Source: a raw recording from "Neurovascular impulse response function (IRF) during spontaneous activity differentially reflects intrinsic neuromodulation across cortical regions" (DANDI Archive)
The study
The authors image the dorsal cortex of awake, head-fixed mice with a wide-field microscope during spontaneous activity, and ask whether the coupling between neuronal activity and blood vessels depends on neuromodulation and arousal, and whether it differs across cortical regions.

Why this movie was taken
It is one of many resting recordings, not chosen for what it shows, so it may be uneventful. No stimulus is given. The mouse is a 131-day-old male Thy1-jRGECO1a with a GRAB-NE sensor. One of two imaged hemispheres is shown, front up, midline at left, though the picture may be rotated or mirrored. Four simultaneous panels of the same field, left to right: neuronal calcium (jRGECO1a dF/F), norepinephrine (GRAB-NE dF/F), total hemoglobin change (blood volume; rises as vessels dilate) and deoxyhemoglobin change. Brighter means more, on a fixed linear scale per panel. The clip runs 0 to 28 s in 141 frames, about 0.2 s apart, each averaging two frames of a 10 Hz processed change-from-baseline movie, lightly smoothed. It is an excerpt (frames 7051-7332 of 9000). Black lies outside the brain mask. Single cells are not resolved; scale is not recorded; no pupil or whisking trace is supplied. In panels 1-2, vessel outlines or dimming as vessels dilate can be artefacts. No motion or bleaching correction was added to the processed movies.

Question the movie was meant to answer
How do calcium, norepinephrine and hemoglobin signals vary over time and across the cortex during spontaneous activity, and how, if at all, are they related?

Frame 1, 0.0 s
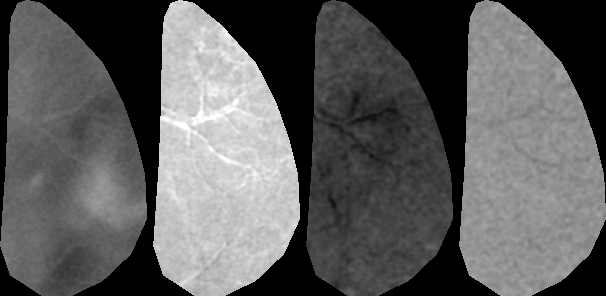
The cortex starts with slightly less blood than its baseline and a GRAB-NE signal about 1% above it. That signal is raised across the whole hemisphere, as expected when locus coeruleus axons, which branch throughout cortex, release norepinephrine broadly, but an offset this small is weak evidence of high noradrenergic tone, and arousal is not measured here. Total hemoglobin is low throughout, lowest along a branching tree that converges on the midline. That course suits pial veins heading for the sagittal sinus, and the tree's slightly lower deoxyhemoglobin would then mean better-oxygenated blood. The same branches stand out in GRAB-NE, but less blood absorbs less light, so that outline is probably optical rather than local release.

Neuronal calcium is organised differently. jRGECO1a, in Thy1-expressing excitatory neurons, reports pooled activity of cell bodies and neuropil, and it is raised in a posterolateral patch, probably somatosensory cortex, and in a small spot nearer the midline, while a posterior area, possibly visual, is quieter.

In other work, local firing dilates arterioles within about a second or two, bringing oxygenated blood that washes out deoxyhemoglobin. Norepinephrine can constrict vessels through adrenergic receptors, but locus coeruleus stimulation has both lowered and raised cortical flow (PMC12516802). The recording probes how these influences combine without a stimulus. One frame cannot show whether any signal is rising or falling.

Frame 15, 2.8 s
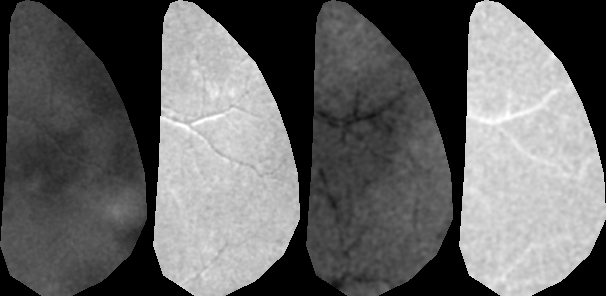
The cortex passes through one quick cycle of oxygen depletion and inflow and then begins another. Total hemoglobin bottoms at 0.4 s and deoxyhemoglobin peaks at 0.8 s. By 1.6 s volume has risen about 1.5 µM and deoxyhemoglobin has fallen back near its starting level, the pairing expected when arterioles dilate and oxygenated blood displaces deoxygenated blood. Volume then drops again to 2.4 s while deoxyhemoglobin climbs to a higher level by 2.8 s, so extraction is probably outpacing supply once more.

Excitatory activity is brief and shifting. The first posterolateral patch fades as jRGECO1a rises modestly over medial and posterior cortex, peaking near 0.8 s. This broad rise comes just before the inflow and could contribute, but it coincides with low blood volume, so reduced absorption may exaggerate it. Lateral and frontal foci flare at 2.2 s, and by 2.8 s only a small posterolateral focus remains.

GRAB-NE falls everywhere between 1.0 and 1.4 s and recovers by 1.8 s. The fall is abrupt and coincides with the volume rise, so hemoglobin absorption explains it at least as well as norepinephrine clearance. Paired bright and dark vessel edges suggest brain movement, which may contaminate all these signals.

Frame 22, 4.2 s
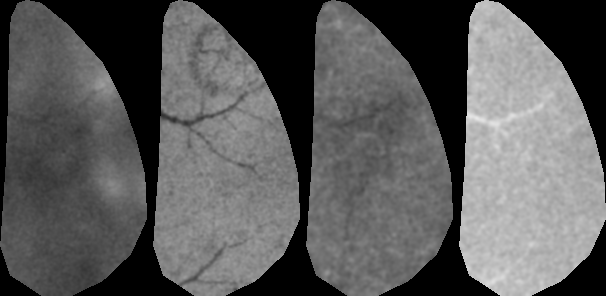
The cortex switches again from oxygen depletion to fresh inflow. Deoxyhemoglobin peaks near 3.6 s, then falls across the hemisphere as total hemoglobin rises by about 0.7 µM between 3.8 and 4.0 s, as expected when arterioles dilate and oxygenated blood displaces deoxygenated blood. Volume recovers last in the central cortex.

GRAB-NE rises briefly at 3.4 s and falls from 3.6 s, slightly before most of the volume rise. Norepinephrine clearance could be relieving adrenergic constriction, but hemoglobin absorption can also dim the sensor, and the darkening vessels suggest it contributes.

Excitatory neurons change more locally. An anterolateral area goes quiet at 3.0–3.2 s, becomes a focus of activity at 3.8–4.0 s, and is joined by a mid-lateral focus at 4.2 s. These foci are too late and too confined to explain the widespread hemodynamic reversal. A weak hemisphere-wide calcium rise at 3.4 s is early enough, but it coincides with a momentary drop in volume and may be partly optical.

The main midline-converging branch gains deoxyhemoglobin more strongly than the surrounding tissue, as expected of a draining vein.

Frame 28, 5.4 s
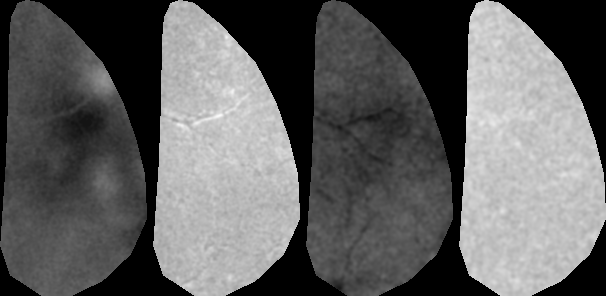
The inflow described earlier was short-lived, and the cortex is returning to low blood volume with a higher GRAB-NE signal. Total hemoglobin changes little until 4.6 s, drops by about 0.8 µM at 4.8 s and stays low, while deoxyhemoglobin, after a further fall at 4.4 s, holds and then climbs at 5.2–5.4 s. Renewed constriction with continuing oxygen extraction could produce this sequence.

GRAB-NE bottoms at 4.4 s, jumps by 4.6 s, pauses until 5.0 s and then climbs again across the hemisphere. The jump comes before the volume loss, so reduced absorption alone explains it poorly; norepinephrine release driving constriction fits, but the lead is a single step of 0.2 s and shifting vessel edges leave brain movement possible. Less absorption probably adds to the later rise.

Excitatory neurons stay locally patterned: the anterolateral focus dims at 4.4 s, returns and peaks near 5.2 s, and the mid-lateral focus persists, weakening late. Between them, a patch quiets from 4.6 s, overlapping especially low blood volume. That volume deficit was already faintly present, so the quieting probably did not start it.

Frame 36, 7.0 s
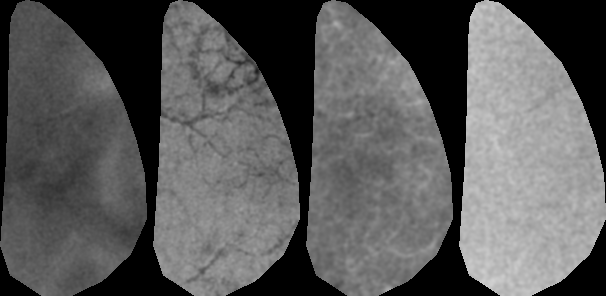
The cortex passes from deepening oxygen depletion into another, slightly stronger inflow. Total hemoglobin bottoms near 5.8 s, clearly recovers by 6.4 s and is higher still at 6.8–7.0 s, while deoxyhemoglobin peaks around 6.0–6.4 s and then falls everywhere, the pairing expected when arterioles dilate. The large tree converging on the midline gains deoxyhemoglobin most, as expected of a draining vein.

As volume rises, a separate, finer mesh, densest anterolaterally, darkens in GRAB-NE by 6.8 s, while fine vessels elsewhere also stand out in total hemoglobin. These are probably small vessels filling with blood and absorbing light, not sites of norepinephrine loss. GRAB-NE also falls slightly by 6.0 s, while volume is still low, so waning noradrenergic constriction remains possible.

Excitatory activity peaks anterolaterally at 5.6–6.0 s and spreads weakly toward the midline before fading by 6.4 s. That precedes dilation and may contribute, but the inflow extends well beyond this focus.

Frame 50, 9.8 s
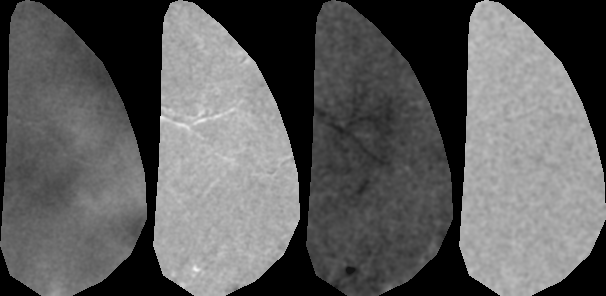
The inflow ends, recurs once more and ends again, with no clear lead from norepinephrine. Total hemoglobin drops by about 0.9 µM across the hemisphere at 8.0 s while GRAB-NE is still low; GRAB-NE recovers only by 8.4 s. Deoxyhemoglobin, lowest near 7.6–7.8 s, climbs to a peak at 8.6 s and is already falling as total hemoglobin rises again to a peak at 9.0 s. The sequence of volume loss, deoxyhemoglobin rise, inflow and washout therefore repeats the earlier ones about two seconds after the last. By 10.0 s volume is low again and deoxyhemoglobin is starting to climb.

Such regular, hemisphere-wide cycling suggests a rhythm in vessel tone, blood pressure or breathing rather than separate local triggers. GRAB-NE dips briefly at 9.4 s just as volume is falling, which absorption would not predict; it lasts a single frame, so it says little. The main tree's contrast also flips in GRAB-NE, so movement or absorption contributes.

Excitatory activity shifts from a lateral band at 7.4 s to a strong posterolateral focus at 8.0 s, subsides by 8.8 s, then returns posterolaterally and broadens. No matching local volume rise is evident, though lateral cortex often retains more blood than the central territory.

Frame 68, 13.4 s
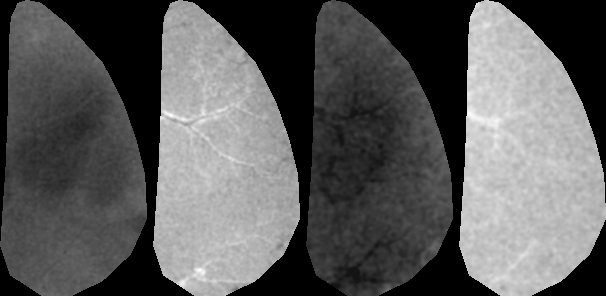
The cortex fails to sustain a weaker inflow and ends with its central territory both quieter and emptier of blood. Total hemoglobin recovers from its 10.0 s low to about baseline at 11.0–11.4 s, then falls unevenly to 13.4 s, most deeply in central cortex. Deoxyhemoglobin falls alongside the recovery, to a brief low at 11.4 s, as expected of modest washout. It then climbs everywhere, strongest in the main tree at 13.4 s, as expected if restricted flow leaves extraction outpacing supply.

Excitatory activity stays mainly lateral and patchy until about 12.2 s, then wanes as a broad central area quiets by 12.8–13.4 s. This area largely overlaps the volume deficit, suggesting that reduced local drive helps arterioles narrow there; but medial-central cortex was already low in both, so order is unclear.

GRAB-NE dips at 11.0 s, when volume has recovered, and is higher again by 13.0–13.4 s, somewhat more over medial and posterior cortex than frontally and laterally. Norepinephrine might therefore support the constriction there, but reduced absorption where blood has left would give a similar pattern.

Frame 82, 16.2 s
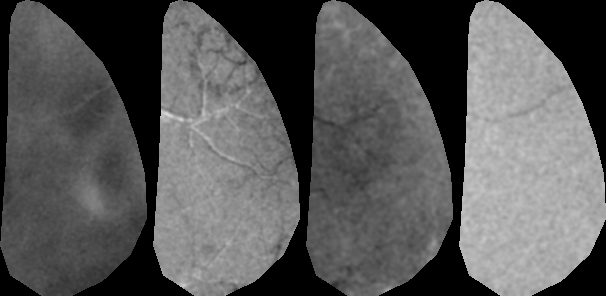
The cortex enters a slower, more gradual inflow. Total hemoglobin recovers across the hemisphere by 14.4 s, stalls through 15.2 s, then rises again to about 0.5 µM above baseline by 15.8 s and holds, with the central territory still lagging. Deoxyhemoglobin eases in two similar steps, by 14.4 s and again after 15.2 s, as expected when dilating arterioles bring oxygenated blood faster than tissue extracts it. The main trunk and its anterior branch change from deoxyhemoglobin-rich to slightly poor, consistent with drainage of better-oxygenated blood, though movement could contribute.

GRAB-NE dips at 14.4 s, rebounds at 14.8 s, then declines to 16.2 s, when the anterolateral mesh darkens again. Waning noradrenergic constriction is possible, but it has no clear lead and added absorption would produce the same dimming.

Central excitatory neurons fluctuate and are quiet again at 14.4–14.8 s, after blood volume has begun recovering, so renewed central firing probably did not start the inflow. The strong posterolateral focus at 16.2 s also comes too late.

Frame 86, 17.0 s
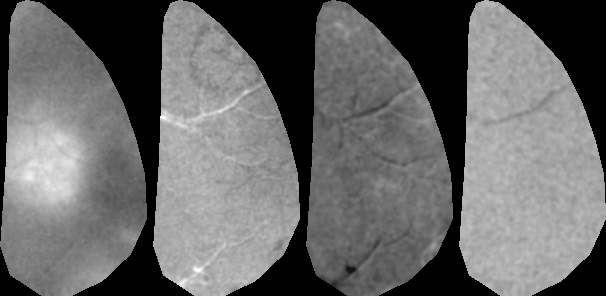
Excitatory neurons in medial-central cortex fire together in the strongest, broadest event so far. The posterolateral focus shrinks at 16.4 s. By 16.6 s jRGECO1a has jumped across most of the hemisphere, and separate medial and central foci then grow and merge by 17.0 s into one large active territory, while a lateral patch rises much less. This growth suggests recurrent excitation binding neighbouring areas, possibly limb and trunk sensorimotor cortex. Paired vessel edges in total hemoglobin hint at brain movement, so the mouse may be moving, but no behaviour is recorded. Vessel shifts could not create so broad and smooth a calcium rise.

The slow inflow pauses and then resumes: total hemoglobin dips at 16.4–16.6 s, especially along the main tree and a posterior vessel, then passes its earlier level by 17.0 s. That rise is shared by frontal, lateral and medial cortex, so it does not yet match the active territory, as expected given the vascular delay. Deoxyhemoglobin changes little. GRAB-NE rises slightly and diffusely as the anterolateral mesh fades, so wider noradrenergic arousal is possible, but changing absorption is too.

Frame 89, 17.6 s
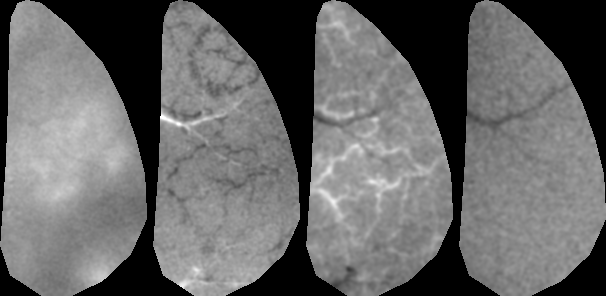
Excitatory firing spreads from the medial-central territory to most of the hemisphere, and arterioles over it dilate, the first vascular response here that convincingly follows a matching neuronal event. The territory strengthens at 17.2 s, and at 17.4 s jRGECO1a peaks there while frontal, lateral and posterior cortex also rise, even the lateral patch. In that same frame a fine branching network gains total hemoglobin within and just lateral to the territory, about 0.8 s after jRGECO1a began rising. By 17.6 s the network is stronger and reaches lateral and anterior cortex, and volume has grown most medially. In other work, dilation spreads upstream from arterioles into pial arteries in awake mice (PMC7481125), which may help recruit these branches.

Deoxyhemoglobin falls across the hemisphere, especially anteriorly and in the main trunk, consistent with oxygenated inflow and better-oxygenated venous drainage. At 17.6 s activity is already weaker and patchier, so neurons are subsiding as volume rises.

GRAB-NE dims mainly at 17.6 s and darkens along the same central branches, where absorption by added blood is likely. The anterolateral mesh darkens too, with a smaller volume gain. Norepinephrine's contribution remains unresolved.

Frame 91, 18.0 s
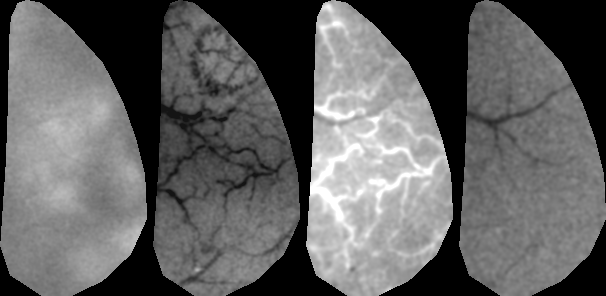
The arterial response is accelerating into hyperemia across the hemisphere. Total hemoglobin climbs at 17.8 s and much faster by 18.0 s, as branches entering from the midline and the lateral edge fill along their length and the tissue between them gains blood too. Dilation is strongest near the medial-central territory that fired from 16.6 s, but now includes frontal and posterior branches. Conducted dilation, the brief hemisphere-wide firing at 17.4 s or a brain-wide arousal signal probably adds to local coupling.

The main trunk gains little volume while it and its finer tributaries lose deoxyhemoglobin relative to nearby tissue. This strengthens its identity as a vein, now draining better-oxygenated blood. Tissue deoxyhemoglobin falls steadily too, now almost 3 µM below its level at 17.0 s.

Excitatory activity continues to fragment into weaker medial, central and lateral foci, so volume is rising while its likely trigger fades.

GRAB-NE dims everywhere and darkens along the filling arterioles, closely mirroring blood volume. Absorption probably explains much of this; a true norepinephrine fall cannot be separated.

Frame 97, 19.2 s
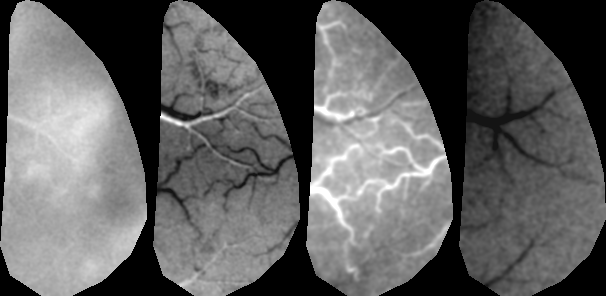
The hyperemia peaks and begins to subside, while oxygen washout follows just behind it. Total hemoglobin is highest at about 18.2–18.4 s, some 1.6–1.8 s after the broad excitatory event began, then falls in the tissue by 18.8 s while the main arterial branches stay engorged. Deoxyhemoglobin, falling steadily since 17.2 s, levels off only at 18.6–18.8 s, lowest frontally and in the midline-converging tree, and remains low. This delay of about 0.4 s fits oxygenated blood passing from arterioles through capillaries to veins, with supply still exceeding extraction, and firmly supports that tree being venous.

Excitatory neurons subside by 18.4–18.8 s, though jRGECO1a stays well above its level before the first event. They then fire broadly again by 19.2 s across medial-central and anterolateral cortex and along the posterolateral edge, with the lateral patch still lower. Any vascular response to this second event should come later.

GRAB-NE bottoms centrally at 18.4 s, near peak volume, and recovers as tissue blood declines. The vein brightens as it loses deoxyhemoglobin, so absorption clearly shapes this signal; norepinephrine release remains possible.

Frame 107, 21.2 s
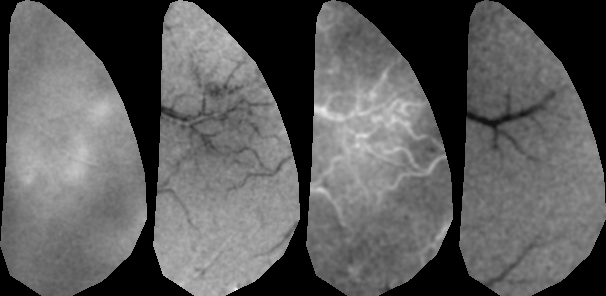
Blood supply is narrowing from a hemisphere-wide hyperemia to the territory where excitatory neurons are firing. jRGECO1a is strong in an anterolateral focus from 19.4 s, grows medially by 19.8 s, and both join in the movie's strongest event at 20.2–20.4 s. After a partial lull at 20.6 s both fire again. By 21.2 s the signal has weakened, but medial-central and anterolateral neurons are still active. The lateral patch stays much lower behind a sharp edge, suggesting recurrent coupling among selected areas, perhaps sensorimotor.

Fine central and anterolateral branches gain total hemoglobin from 19.8 s, most clearly by 20.8 s, while the large arteries subside; anterolateral tissue reaches its own volume peak, about 4 µM, at 20.8 s. By 21.2 s frontal and posterior tissue has fallen to about 0.5 µM but this region still holds about 3 µM, so local activity probably sustains dilation there. Deoxyhemoglobin stays on a low plateau until 20.4 s and then recovers, though the main vein still drains oxygen-rich blood and now seems to gain volume, as expected downstream.

GRAB-NE ends high where blood has left and low where it remains. Norepinephrine-driven constriction fits, but so does hemoglobin absorption.

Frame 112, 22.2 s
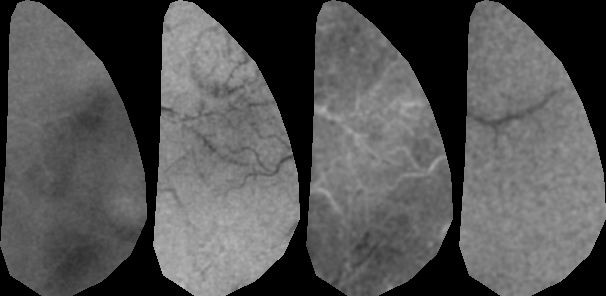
The local hyperemia shrinks as the excitatory neurons that probably sustained it fall silent. Medial-central neurons strengthen briefly at 21.4 s as the anterolateral focus fades. Activity wanes by 21.6 s and gives way to broad quiet, deepest in anterolateral and posterior cortex, with only a weak posterolateral focus at 22.2 s.

Central tissue and branches hold most of their blood until about 22.0 s and then subside, but at 22.2 s central tissue still has clearly more blood than frontal or posterior cortex, and the larger lateral artery stays engorged. Volume thus declines later than calcium, as expected of a vascular response that follows neurons by about a second.

Deoxyhemoglobin jumps at 21.4 s and stays higher, and the main vein loses about half of its oxygen-rich contrast, consistent with washout weakening. Shifted vessel edges then suggest movement exaggerated the jump.

GRAB-NE increases at first, including centrally by 22.0 s as blood leaves, then slips at 22.2 s. Norepinephrine could drive the constriction, but lower absorption fits too. The anterolateral mesh remains dark while the volume it holds also remains raised, so absorption is a sufficient explanation there.

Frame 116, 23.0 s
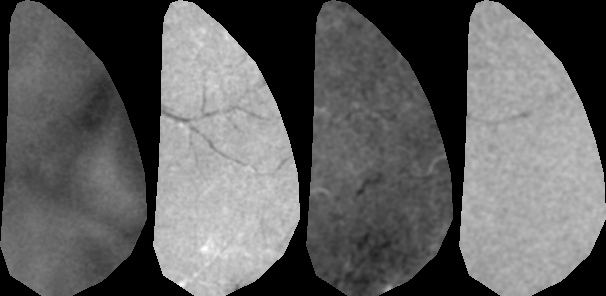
The cortex is now constricting as a whole, and extraction is again outpacing oxygen supply. Total hemoglobin changes little at 22.4 s, then falls across the hemisphere to near its baseline by 23.0 s, and even the lateral artery that had stayed engorged fades. Deoxyhemoglobin climbs, mostly after 22.6 s. The main vein still carries oxygen-rich blood at 22.4 s; its contrast largely disappears by 22.8–23.0 s, ending the washout.

GRAB-NE climbs broadly, clearly by 22.6 s, when most of the volume loss is still ahead. Norepinephrine-driven constriction is therefore plausible, although falling absorption must add to the rise and the lead is only a frame or two. The anterolateral mesh fades with it, as expected as its vessels lose blood, while the venous tree darkens, probably from more deoxygenated blood; paired edges at 22.4 s also suggest movement.

Excitatory activity passes from a posterolateral focus to central-lateral foci, then a broader lateral territory by 23.0 s. Blood volume falls there too, so local firing has not yet countered the constriction.

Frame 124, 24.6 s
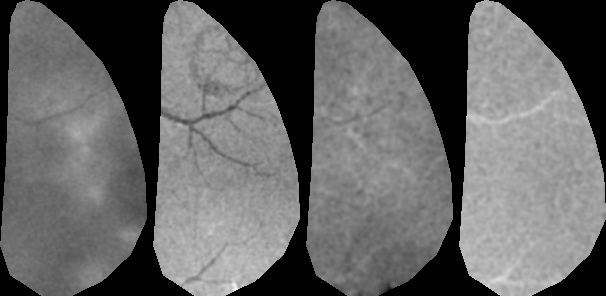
The cortex reaches its deepest oxygen depletion since about 6 s and then turns into a new inflow. Total hemoglobin bottoms near 23.6 s, most deeply in posterior cortex, while deoxyhemoglobin jumps and peaks at 23.8 s, a little short of its highest early level. The midline-converging vein and a posterior vein carry the strongest signal, as expected when slow flow lets tissue extract more oxygen. By 24.4–24.6 s volume recovers broadly as deoxyhemoglobin falls, consistent with arteriolar dilation and washout; posterior cortex lags.

Excitatory activity peaks laterally at 23.2 s, and lateral tissue, which lost little blood, is among the fullest at 23.8 s. Medial-central neurons then rise to a brief peak at 23.8 s, about 0.6 s before the main volume step there, so local firing may contribute in both places. Scattered posterolateral foci follow, then a broader central-lateral territory by 24.4–24.6 s, too late to start the inflow.

GRAB-NE dims slightly by 23.4–23.6 s, before volume rises, and more by 24.2–24.6 s as the anterolateral mesh returns. Waning noradrenergic constriction fits, but rising deoxyhemoglobin, then added blood, also absorbs light; the veins darken most near the deoxyhemoglobin peak.

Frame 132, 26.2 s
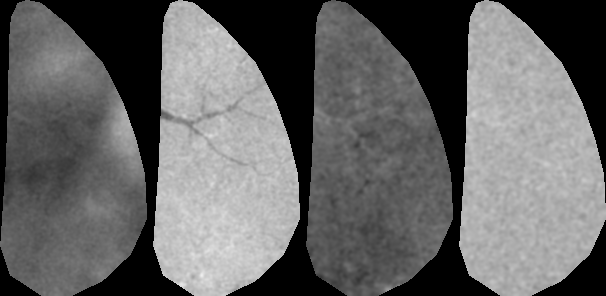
The inflow ends and blood volume drops back to about its baseline. Total hemoglobin peaks at about 24.8–25.2 s, with the midline-converging tree and central branches filled but posterior cortex lagging, then falls by nearly 1 µM everywhere within one step at 25.4 s and drifts down until 26.0 s. Deoxyhemoglobin drops by 25.2 s and the main vein turns oxygen-rich; by 26.2 s both signs of washout have reversed, as expected when supply drops.

Central-lateral firing subsides by 24.8 s. A central territory looks slightly quieter at 25.2 s but is clearly so only from 25.6–26.0 s, after volume has fallen. Lost local drive therefore probably did not start the drop, and its simultaneous appearance in posterior, frontal and lateral cortex points to a wider influence, such as a systemic pressure change or movement. Activity shifts to frontal and lateral-edge foci by 26.2 s, with no matching inflow yet.

GRAB-NE dips at 24.8 s, then rebounds by 25.2 s while volume is still high, so norepinephrine release could be driving the constriction. Falling deoxyhemoglobin would also brighten it, and doubled vessel edges suggest movement. Its further rise by 26.2 s comes with little change in volume.

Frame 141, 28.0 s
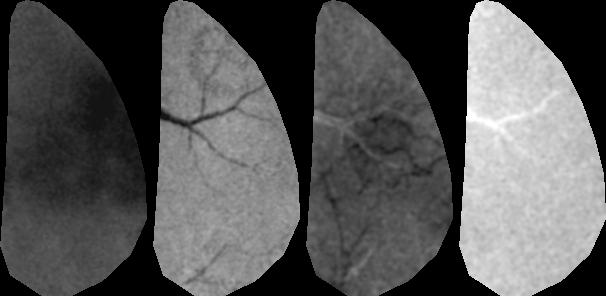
The cortex ends the clip with selected arteries narrowing and extraction outpacing supply. From 26.8 s, and most sharply at 28.0 s, the central-lateral arteries and a medial-posterior branch lose total hemoglobin relative to surrounding tissue, as expected when their walls narrow. Tissue volume itself stays near baseline, dipping clearly only in medial and anterolateral cortex at 28.0 s. Deoxyhemoglobin climbs everywhere from 26.4 to 27.4 s and stays high, filling the main vein, which also holds relatively more volume.

Excitatory neurons across medial-central and anterolateral cortex fall abruptly quiet at 26.4 s. Their flanks recover briefly at 26.8 s, while the medial centre recovers little. Quiet then covers an anterolateral-to-lateral band at 27.0–27.2 s as posterior cortex stays active, and becomes broad by 28.0 s. This silencing starts before the arteries visibly narrow in overlapping territory, so lost local drive probably contributes.

GRAB-NE stays high through 27.0 s, then declines while the arteries remain narrowed. A delayed effect of norepinephrine is possible, though rising deoxyhemoglobin may also dim the sensor. The frontal part of the anterolateral mesh darkens without any volume gain, so that mesh is not a reliable sign of dilating arterioles.

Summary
Excitatory neurons fire in shifting patches, arterioles set blood inflow, tissue extracts oxygen, and veins drain what remains. Norepinephrine can influence both neurons and vessels.

The cortex began with slightly low blood volume and GRAB-NE about 1% above baseline. For the first eleven seconds it cycled between oxygen depletion and small inflows, with volume peaks near 1.6, 4.2, 7.0, 9.0 and 11.2 s; a slower inflow followed at 14–16 s. From 16.6 s, medial-central neurons fired together, and at 17.4 s much of the hemisphere joined. Their arterial branches filled by 17.4 s, hyperemia spread across the hemisphere and peaked at 18.2–18.4 s, and deoxyhemoglobin stayed lowest from 18.6 to 20.4 s. The strongest calcium event, at 20.2–20.4 s, kept central and anterolateral tissue full while frontal and posterior tissue emptied by 21.2 s; this local hyperemia then faded over about two seconds. After depletion near 23.8 s and another inflow peaking around 25 s, the clip ended at 28.0 s with quiet neurons, narrowed-looking arteries, tissue volume near baseline and deoxygenated blood filling the midline-converging vein.

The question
This movie answers it partly. Calcium is regional and fast, whereas GRAB-NE and deoxyhemoglobin vary mostly hemisphere-wide, and blood volume has both global and local components. The clearest neurovascular sequence runs from 16.6 to 18.8 s: calcium, then arterial volume after about 0.8 s, peak volume at 1.6–1.8 s, then the deoxyhemoglobin low about 0.4 s later. The 20–22 s frames add local matching. In another recording of this mouse similar calcium events preceded volume by about 1 s, so the sequence is probably repeatable. Coupling is inconsistent: the small early cycles had no convincing matching activity, and the sudden volume drop at 25.4 s was not preceded by clear neuronal quieting. GRAB-NE mirrors blood volume almost without delay (correlation about −0.8), and hemoglobin changes account for about 60% of its variation; brief apparent leads (4.6, 22.6 s) last only a frame or two. Norepinephrine-driven constriction or absorption could each produce that mirror, and movement adds to the doubt. One clip cannot establish regional coupling differences.

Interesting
1. Blood volume and deoxyhemoglobin cycle about every 2.4 s in the first eleven seconds, and arteries fill with the tissue. Vasomotion in awake mouse cortex is usually slower, 0.05–0.25 Hz (PMC12361817). A systemic pressure rhythm, repeated small movements, or heartbeat undersampled at 10 Hz could explain it. Confidence is moderate for the rhythm, low for the cause. Faster imaging with electrocardiogram, breathing and pressure recording would separate these.

2. A lateral patch rises much less, behind a sharp edge, while neighbouring areas fire at 17.0 and 19.2–21.2 s. It may be a separate sensory area, perhaps whisker cortex, left out of a co-active network. Movement is not an established trigger: in another recording of this mouse, comparable events came without a clear rise in whisking or pupil size. Confidence is moderate that the edge is functional, low on identity. Whisker mapping with body video would test this.

3. The anterolateral mesh darkens in GRAB-NE whenever hemisphere blood volume rises, although its own volume gain is small. It also shows in another recording of this mouse. It could be small arterioles, overlying meningeal vessels, or poorly corrected absorption; its darkening at 28.0 s, without added blood, fits none of these simply. Confidence in any cause is low. Intravascular dye with depth-resolved imaging, plus a norepinephrine-insensitive sensor, would separate these.

